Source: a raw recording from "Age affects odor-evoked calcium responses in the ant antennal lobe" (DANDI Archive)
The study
The authors image the antennal lobe of living clonal raider ants (Ooceraea biroi) by volumetric two-photon microscopy during odour delivery, and ask whether odour coding differs between young, nurse-like ants (about two weeks old) and older, forager-like ants (about two months old). Five general odorants, two alarm pheromones and the paraffin oil solvent were given, the odours at 3% or 48%.

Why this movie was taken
It is one trial of that collection, not chosen for what it shows. An 18-day-old worker gets 48% isopropanol, a general odorant, triggered from 2.4 to 7.4 s. GCaMP6s in Orco-positive olfactory sensory neurons reports calcium in their axons in the glomeruli. Right antennal lobe; up is lateral, right anterior. Top row: mean of 4 planes 25-70 µm deep; bottom: 4 planes 85-130 µm deep; other glomeruli are missed. Left: fluorescence, contrast set per row. Right: change from the first 3 volumes (dark grey none, brighter a rise, black a fall). 40 volumes, 1.21 s apart, 0 to 47.18 s; 0.385 µm per pixel. Planes are aligned in x and y only; depth shifts can cause flicker or mottling, and bleaching is uncorrected.

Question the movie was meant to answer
Does calcium in the glomeruli of this young ant change around the isopropanol delivery, and if so where, when and in which direction?

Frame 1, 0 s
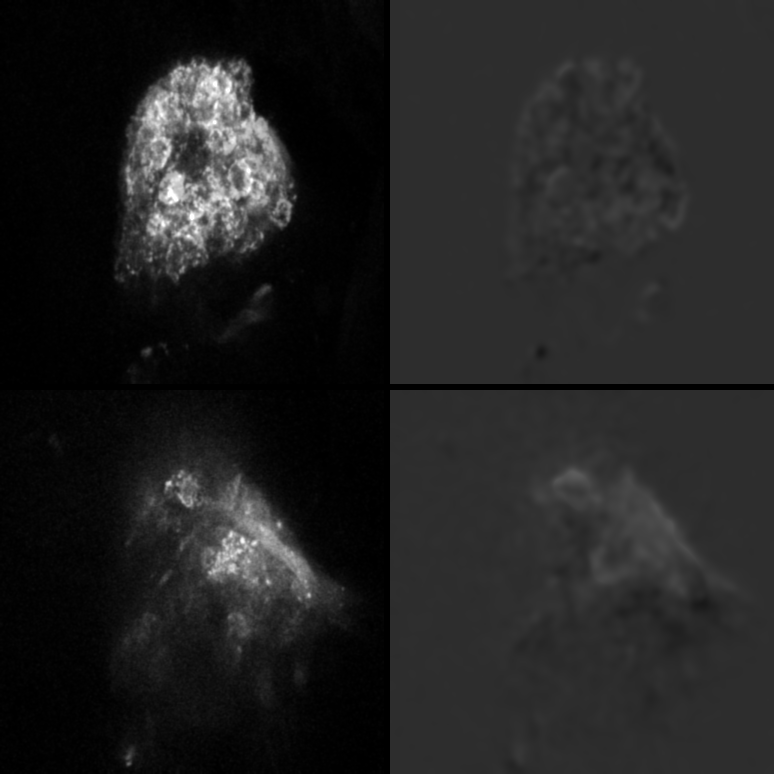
The axon terminals of olfactory sensory neurons fill this antennal lobe, the ant's first olfactory relay. In insects, neurons sharing an odorant receptor generally converge on the same glomerulus, where they drive projection neurons and local interneurons. Orco is the co-receptor that forms ion channels with those receptors; odour binding in the antenna depolarises the neuron, spikes travel down the axon, and calcium enters the terminals to trigger transmitter release. GCaMP6s reports that presynaptic calcium, with a decay slow enough to outlast brief firing. The trial asks which of the sampled glomeruli isopropanol recruits, and whether calcium rises or falls.

The lobe is now at rest, before odour. In the superficial planes, packed glomeruli are visible from resting fluorescence, several as bright rims around dimmer cores, probably because sensory axons end mainly in the glomerular periphery. Deeper, a fibre band along the anterior-lateral edge is probably sensory axons entering from the antennal nerve, beside two granular glomeruli. Differences in resting brightness may reflect axon density or GCaMP level as much as activity. The change maps show only faint mottling and, deeper, weak paired rises and falls along structural edges; this volume belongs to its own baseline, so slight tissue movement explains these better than a calcium response.

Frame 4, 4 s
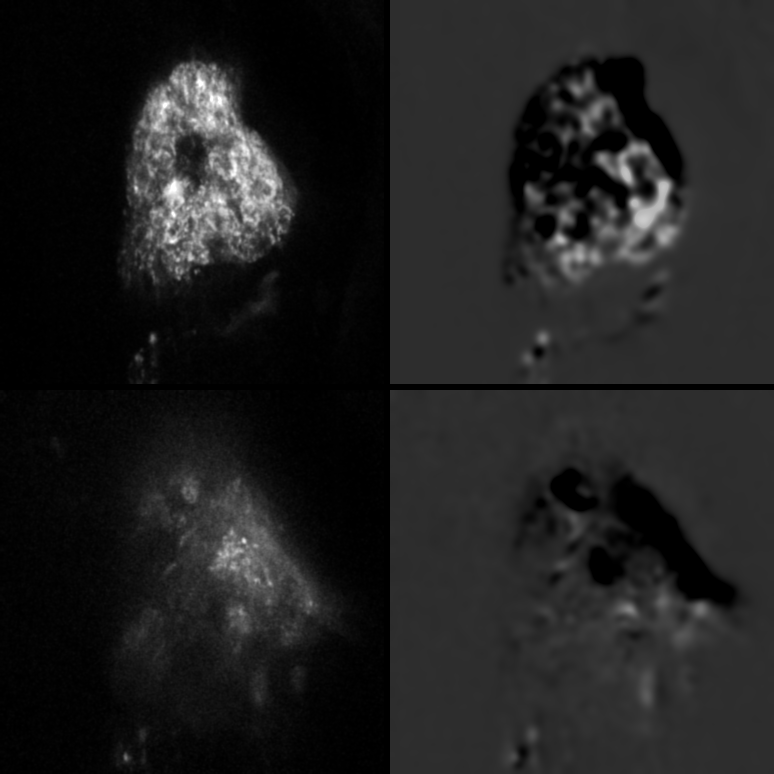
The brain has probably shifted within the head just over a second after the odour trigger, and this hides whatever the sensory terminals are doing. The lobe stayed at rest through about 2 s. By 4 s its anatomy differs: the ringed glomeruli in the superficial planes lose their outlines, the anterior-lateral margin has pulled in, and the deeper fibre band and the more lateral granular glomerulus have almost disappeared. Calcium cannot redraw a lobe's border, and a whole axon bundle is unlikely to go dark within one volume, so the falls there mostly mean that tissue left the sampled planes. The ant may have reacted to the odour or air pulse, or moved spontaneously; one trial cannot say.

The strongest rise is an arc among the anterior superficial glomeruli, with weaker patches medially. Isopropanol-driven calcium entry could contribute, but so could different glomeruli moving into view. A response should persist once the original anatomy returns.

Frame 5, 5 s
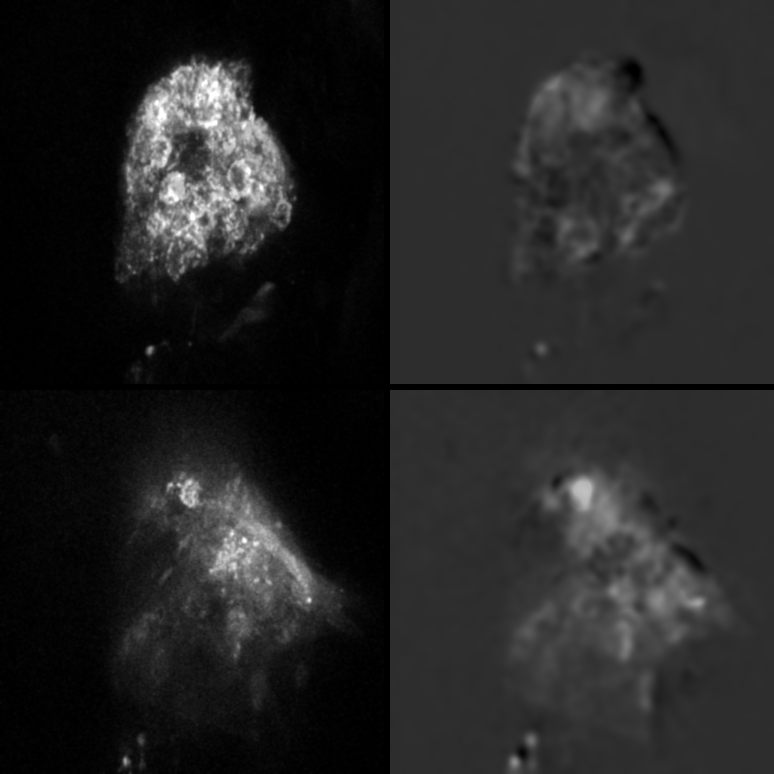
The lateral granular glomerulus now gives the first credible sign of an odour response, about 2.4 s after the trigger. Most of the lobe has moved back: the ringed superficial glomeruli, the deep fibre band and this glomerulus have all reappeared, confirming that their loss at 4 s was displacement. The lateral glomerulus has returned about two thirds brighter than at rest, while the other granular glomerulus beside it has gained only about a tenth. Such an early, strong rise fits isopropanol activating neurons with a sensitive receptor, so that calcium enters their terminals. In two still trials of this ant, with isopropanol and with ethanol, the same glomerulus also leads.

Weaker rises already spread through the territory next to it, the medial deep lobe and the lateral superficial planes. The other isopropanol trial shows the same rises this early without a shift, so they are probably the start of a wider response, although superficial signal above the lateral glomerulus may include out-of-focus light. The anterior arc has weakened, so much of it was probably movement.

The return is incomplete: falls persist along the anterior-lateral margin and at the posterior rim of the lateral glomerulus, so offset still distorts the weak changes. Persistence in place would strengthen the calcium interpretation.

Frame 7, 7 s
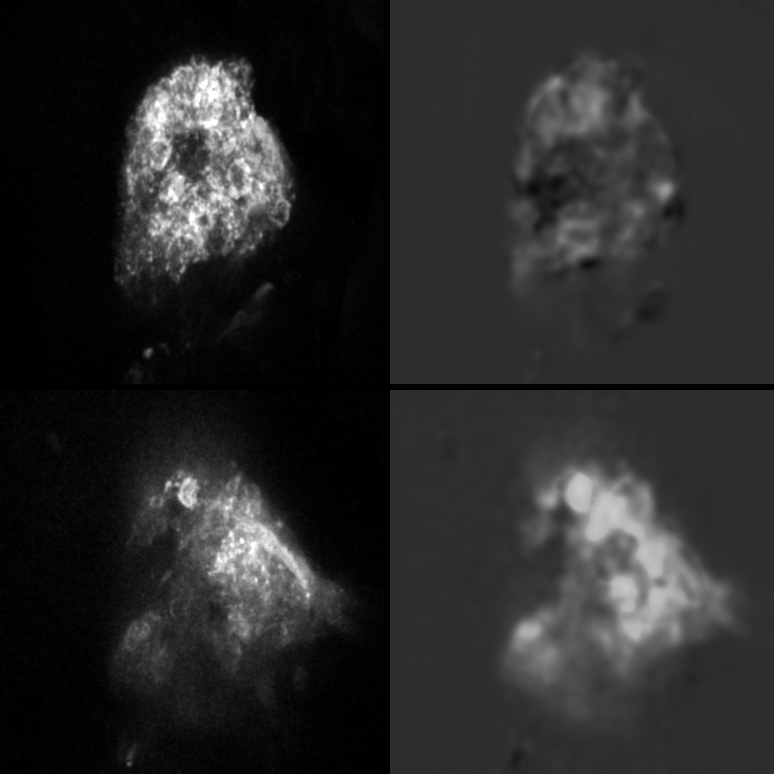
Isopropanol now appears to be recruiting many groups of sensory terminals, most strongly in the deep lobe. The lateral glomerulus has doubled its resting brightness, and GCaMP6s rises steadily in the territory between it and the central granular glomerulus, along the inner side of the axon band, medial to the central glomerulus, and in a separate posterior-medial area. The fibre band and granular glomeruli hold position, and the paired falls along the deep margin have gone, so calcium entry explains this better than displacement.

The central granular glomerulus rises less, by about 30%, partly because its terminals start bright. Its gain could be a weaker response or light from strong neighbours. A 48% source probably also engages lower-affinity receptors; the ramp may combine odour build-up, sustained firing and GCaMP6s accumulation.

Superficial terminals respond too, but modestly: lateral glomeruli gain about a quarter and medial ones somewhat less, while the average across the lobe is only about 12%. A posterior patch falls there by about 15%. Another isopropanol trial of this ant, in which the lobe stayed still, gives much the same superficial pattern, including a posterior fall. The rises are therefore probably calcium, and the fall may be odour-driven inhibition, though a small residual depth shift could contribute.

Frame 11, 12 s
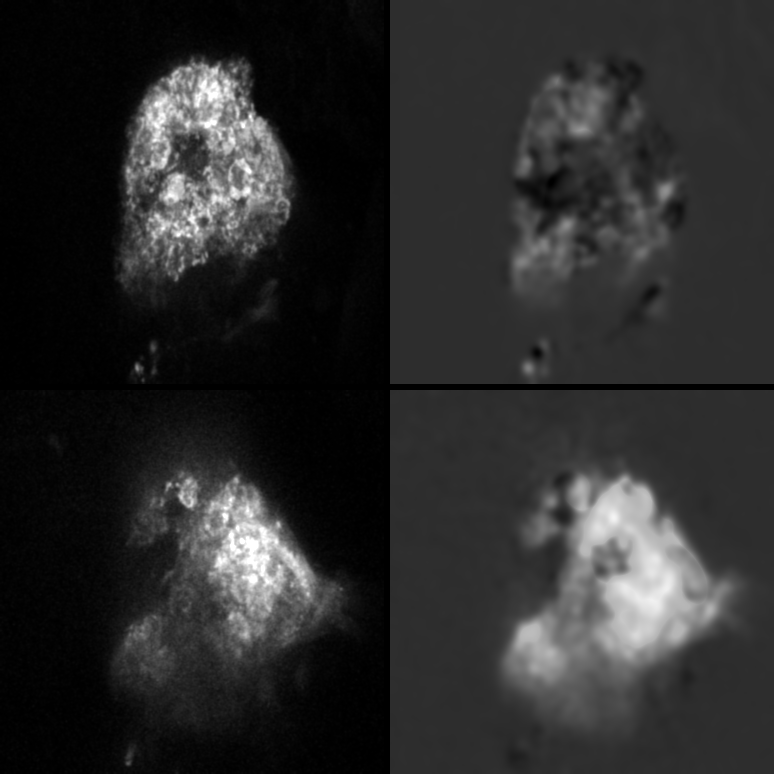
The deep sensory terminals keep accumulating calcium after the valve closes at 7.4 s. The separate patches strengthen and widen through 8 and 10 s, then join by 11-12 s into an almost continuous field from the lateral territory to the medial deep lobe; resting-level fluorescence there brightens too, including the axon band itself. GCaMP6s decay alone could prolong a signal but not build it, so calcium entry probably continues. Isopropanol may linger in the airstream or sensilla, or the receptors may be slow to shut off; in flies, high doses keep sensory neurons firing for seconds after the pulse, from a cause still unsettled (PMC4994068). Later filling of gaps may mean more glomeruli recruited, or out-of-focus light from strong neighbours.

The central granular glomerulus now stands about 40% above rest, against nearly a threefold total brightness in the territory beside it. It looks dark only by comparison, so it is less responsive here rather than silent.

The lateral glomerulus, first to respond, is also first to decline: its rise halves between 8 and 12 s. Its outline stays in place, so this is probably real recovery or adaptation, with perhaps a small offset at its posterior rim. Superficial terminals follow a similar course, peaking at about 14% on average at 8 s and fading to half that by 12 s.

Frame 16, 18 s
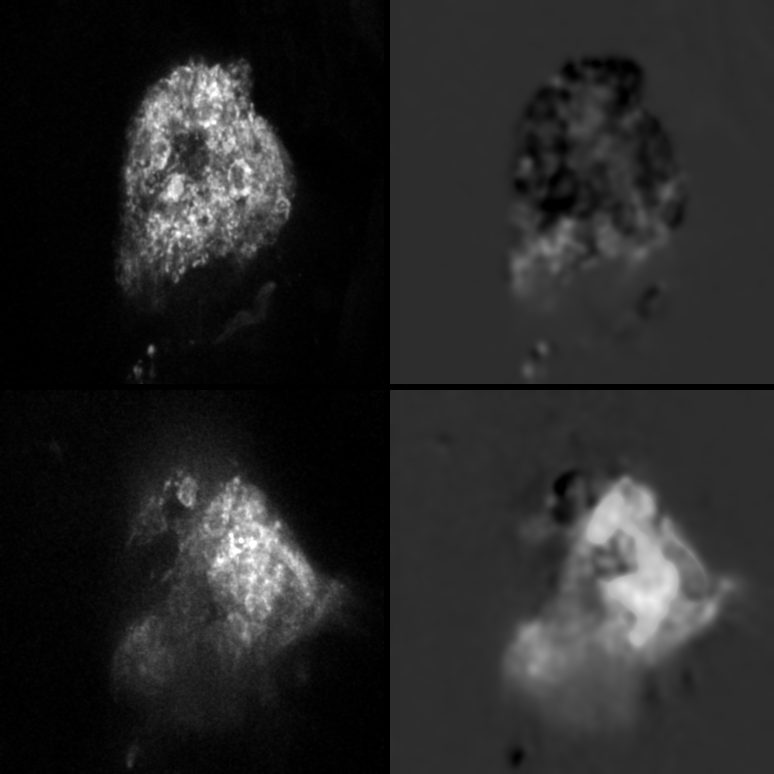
Calcium in the sensory terminals peaks and then begins an uneven recovery. The deep lobe holds its broad rise until about 15 s, nearly 8 s after valve closure, then loses it first in the medial and anterior-medial parts and more gradually in the posterior-medial area. A sharply bordered band stays high, curving from the lateral territory around the anterior side of the central granular glomerulus into the medial deep lobe. These terminals may carry more sensitive receptors that keep firing on residual isopropanol, or may simply have started higher. GCaMP6s decay alone is unlikely to sustain them this long. The gaps that filled by 12 s fade early, fitting weaker recruitment or spill-over light.

The central glomerulus remains roughly a third above rest, well below the band around it.

The lateral glomerulus behaves differently. It falls from about 44% above rest at 13 s almost to its resting level by 18 s, while its ring stays sharp and in place. Its sensory neurons have therefore probably returned to their resting rate while other terminals are still near their peak, and its posterior rim has already dropped below baseline.

Superficial terminals lose their modest rise and drift below baseline in patches, clearest laterally and posteriorly by 18 s. Bleaching or a small depth shift could cause this as readily as reduced calcium. Their modest posterior-medial rise lies above the deep responding area and may share its source.

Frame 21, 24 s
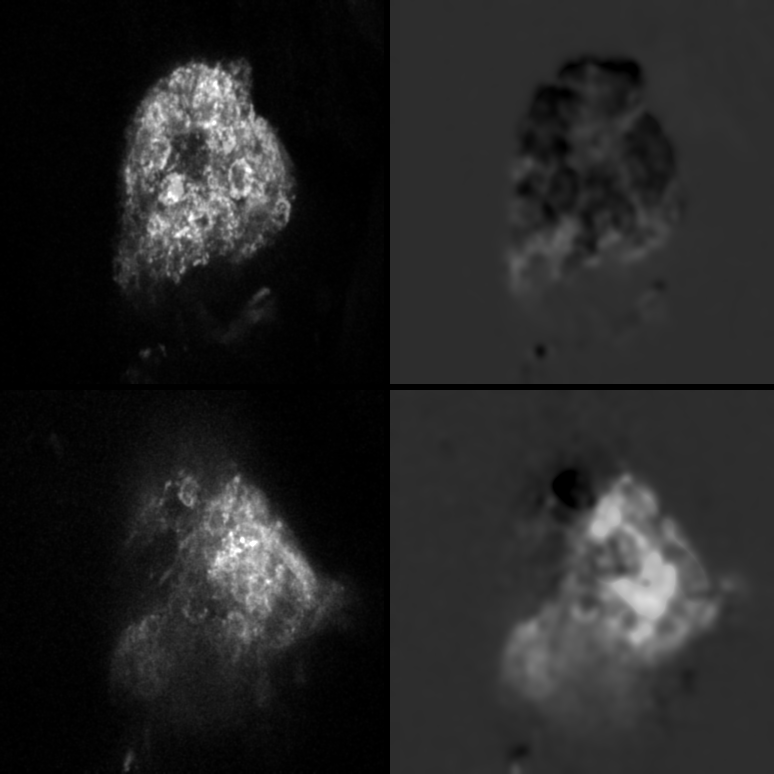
The deep sensory terminals keep recovering, but unevenly, and some still carry raised calcium nearly 17 s after valve closure. The band around the central granular glomerulus shrinks to two strong areas, the lateral territory and a medial core, joined by a weaker strip; the medial margin and posterior-medial area fade more. GCaMP6s decay should be over within a few seconds, so the core probably still receives spikes, from residual isopropanol or receptors slow to shut off. The central glomerulus is still about a quarter above rest.

The lateral glomerulus, the first responder, has now crossed below its resting brightness and lies some 15% under it at 24 s. Its ring remains visible in the same place, so this dark spot is the glomerulus itself, not tissue behind it. The same glomerulus also ends below rest after an early rise in two other trials of this ant, so a real undershoot is likely: its neurons may pause after strong firing, or interneurons may inhibit their terminals.

The medial rise broadens at 19-21 s, then retreats. A small crescent medial to the central glomerulus comes and goes with it, so slight depth shifts explain this better than renewed firing.

Superficial falls persist, now smoother and partly glomerulus-sized, anteriorly as well as laterally. That pattern would fit lowered calcium, but bleaching remains possible. The posterior-medial superficial rise weakens alongside the deep response, supporting a shared source.

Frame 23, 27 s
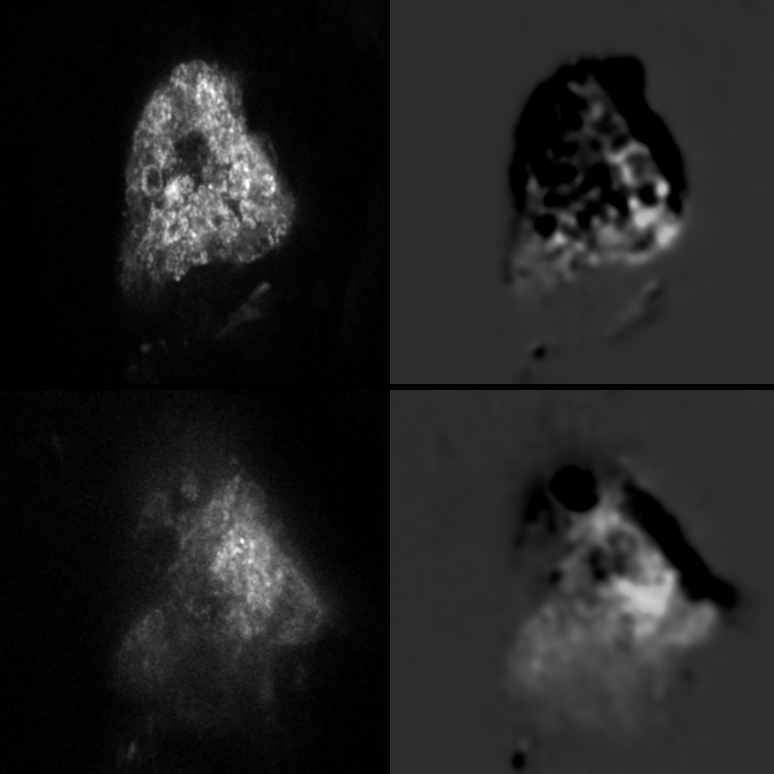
The brain has probably shifted within the head again, interrupting the view of a slow recovery. At 25 s the sensory terminals kept nearly the same pattern as at 24 s, with calcium still raised in the lateral territory and medial core and below rest in the lateral glomerulus. One volume later the whole lobe is narrower, the ringed superficial glomeruli lose their outlines, and the deep axon band disappears, leaving a sharp fall along the anterior-lateral margin. Terminals of many receptor types are unlikely to silence together along an anatomical edge, so this is displacement, not inhibition.

The lateral territory's sudden drop, to little more than half its rise, therefore cannot be read as recovery, nor can the further darkening of the lateral glomerulus be read as more inhibition. The medial core remains bright through the shift, so its calcium probably is still raised.

This resembles the 4 s disturbance but comes nearly 20 s after valve closure, so the ant can move without a fresh odour pulse. The new anterior superficial rises, appearing with the shift, strengthen the view that the 4 s arc was mostly movement.

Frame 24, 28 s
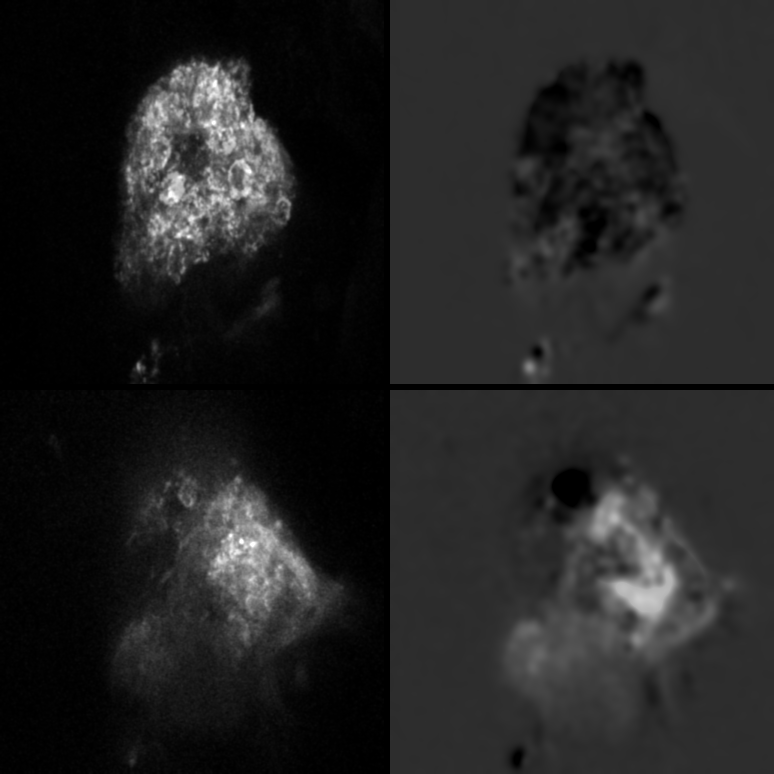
The brain has largely settled back, and the sensory terminals around the central granular glomerulus still hold raised calcium about 20 s after valve closure. The ringed superficial glomeruli and the deep axon band have reappeared within one volume, and the broad anterior-lateral fall has gone, confirming that its loss was displacement. The strong anterior superficial rises vanish too, so they were movement rather than new recruitment.

In the deep lobe, the lateral territory and medial core are again joined by a strip along the anterior side of the central glomerulus. Recovery of this same pattern on realignment supports lasting calcium in particular terminals, from residual isopropanol or from receptors slow to shut off. The posterior-medial area remains only weakly raised.

The round, glomerulus-sized fall beside the lateral territory is the lateral granular glomerulus itself. Its ring has come back into view in its old place, yet it is about 30% dimmer than at rest, where it had been about 20% dimmer just before the shift. Reduced calcium in these early-responding terminals is therefore likely, although a slight remaining offset, suggested by thin rises along the axon band, may deepen it. Superficial falls remain patchy and ambiguous.

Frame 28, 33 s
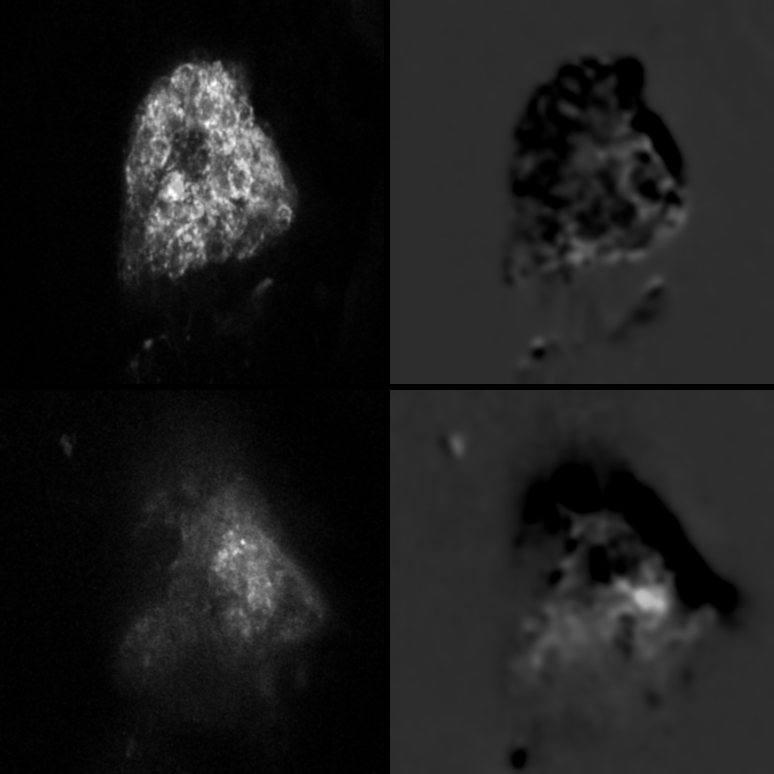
The sensory terminals hold raised calcium almost unchanged through 31 s, nearly 24 s after valve closure, before the brain probably shifts again at 33 s. From 28 to 31 s the lateral territory, its connecting strip and the medial core stay joined around the central granular glomerulus, with only small fluctuations, so recovery has slowed nearly to a stop. Residual isopropanol could keep these neurons firing, or their receptors may be slow to shut off: in fly larvae, some odorants hold one receptor active long after the odour has gone (PMC4735300).

The lateral glomerulus is equally stable in the other direction, staying some 25-30% below its resting brightness with its ring in place. Neighbouring terminals thus sit on opposite sides of baseline at the same time, which a uniform dimming cannot produce. Thin rises along the axon band suggest that some depth offset remains.

By 33 s the axon band and lateral territory are lost together along the anterior-lateral margin, and different glomerular outlines appear superficially. As at 27 s, this is displacement rather than inhibition or sudden recovery, and the new falls within the central glomerulus are suspect too. A smaller medial core remains bright, making it the best candidate for lasting calcium.

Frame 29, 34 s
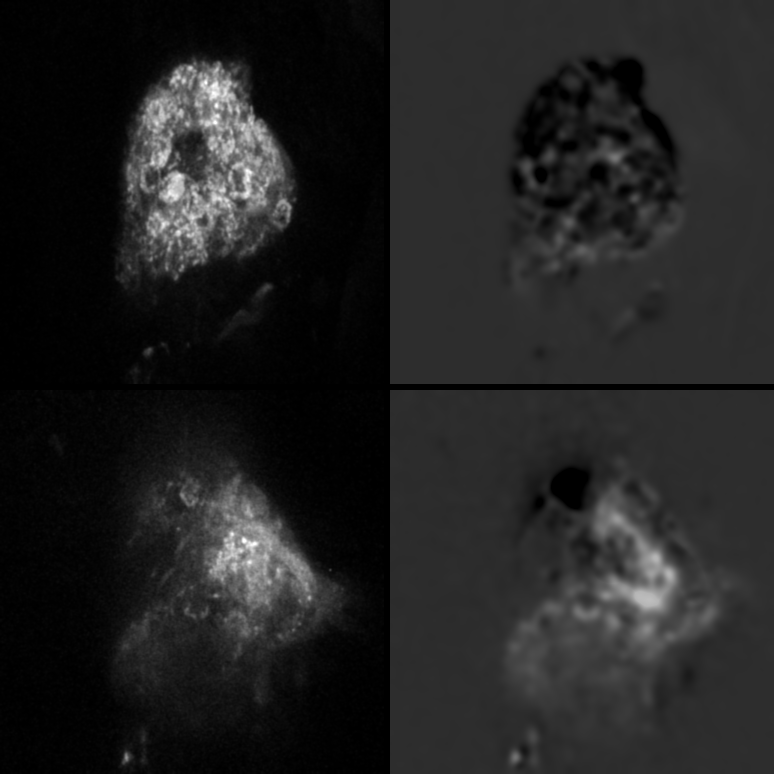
Much of the deep lobe has probably returned to the sampled depth, and its sensory terminals still show raised GCaMP6s signal about 27 s after valve closure. The axon band has reappeared and the broad anterior-lateral fall has gone within one volume, confirming that the 33 s loss was displacement. The strong falls inside the central granular glomerulus have mostly given way to mottling close to its resting level, so they were not inhibition.

A raised band again runs from the lateral territory along the anterior side of the central glomerulus to the medial core. The core stayed bright through both the shift and the return, making it the strongest case for lasting calcium, probably from residual isopropanol or a slow receptor. The lateral territory is weaker.

The lateral glomerulus is back in view and still about a third dimmer than at rest. A dim but recognisable ring supports lowered calcium there more than missing tissue. Realignment is not perfect, because the small crescent medial to the central glomerulus has returned, so a depth offset could explain part of the band and the faint, broad posterior-medial rise. Superficial falls have eased since the shift but remain ambiguous.

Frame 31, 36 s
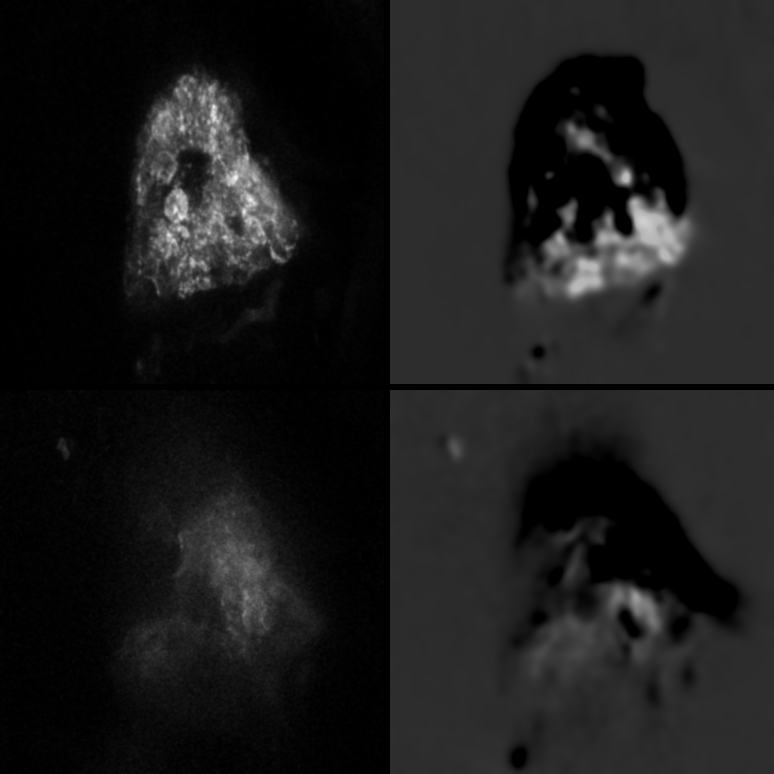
The sensory terminals in the deep lobe still carry raised GCaMP6s signal at 35 s, almost 28 s after valve closure, before the brain probably makes its largest shift so far at 36 s. At 35 s the medial core remains brightest and the band around the central granular glomerulus is intact, while thin rises along the axon band suggest some depth offset. The lateral glomerulus stays about a third below rest with its ring visible, so the first terminals to respond now appear to carry less calcium than before the odour. Superficial falls become more even but do not lift: the average stays about a tenth below baseline, which slow bleaching would explain as well as lowered calcium.

By 36 s the axon band and both granular glomeruli are lost, and the superficial lobe narrows while a recognisable bright glomerulus moves medially. The strong superficial rises along the medial margin, facing equally strong lateral falls, fit this displacement better than new recruitment and inhibition. A reduced rise persists near the medial core, but this volume cannot measure its recovery.

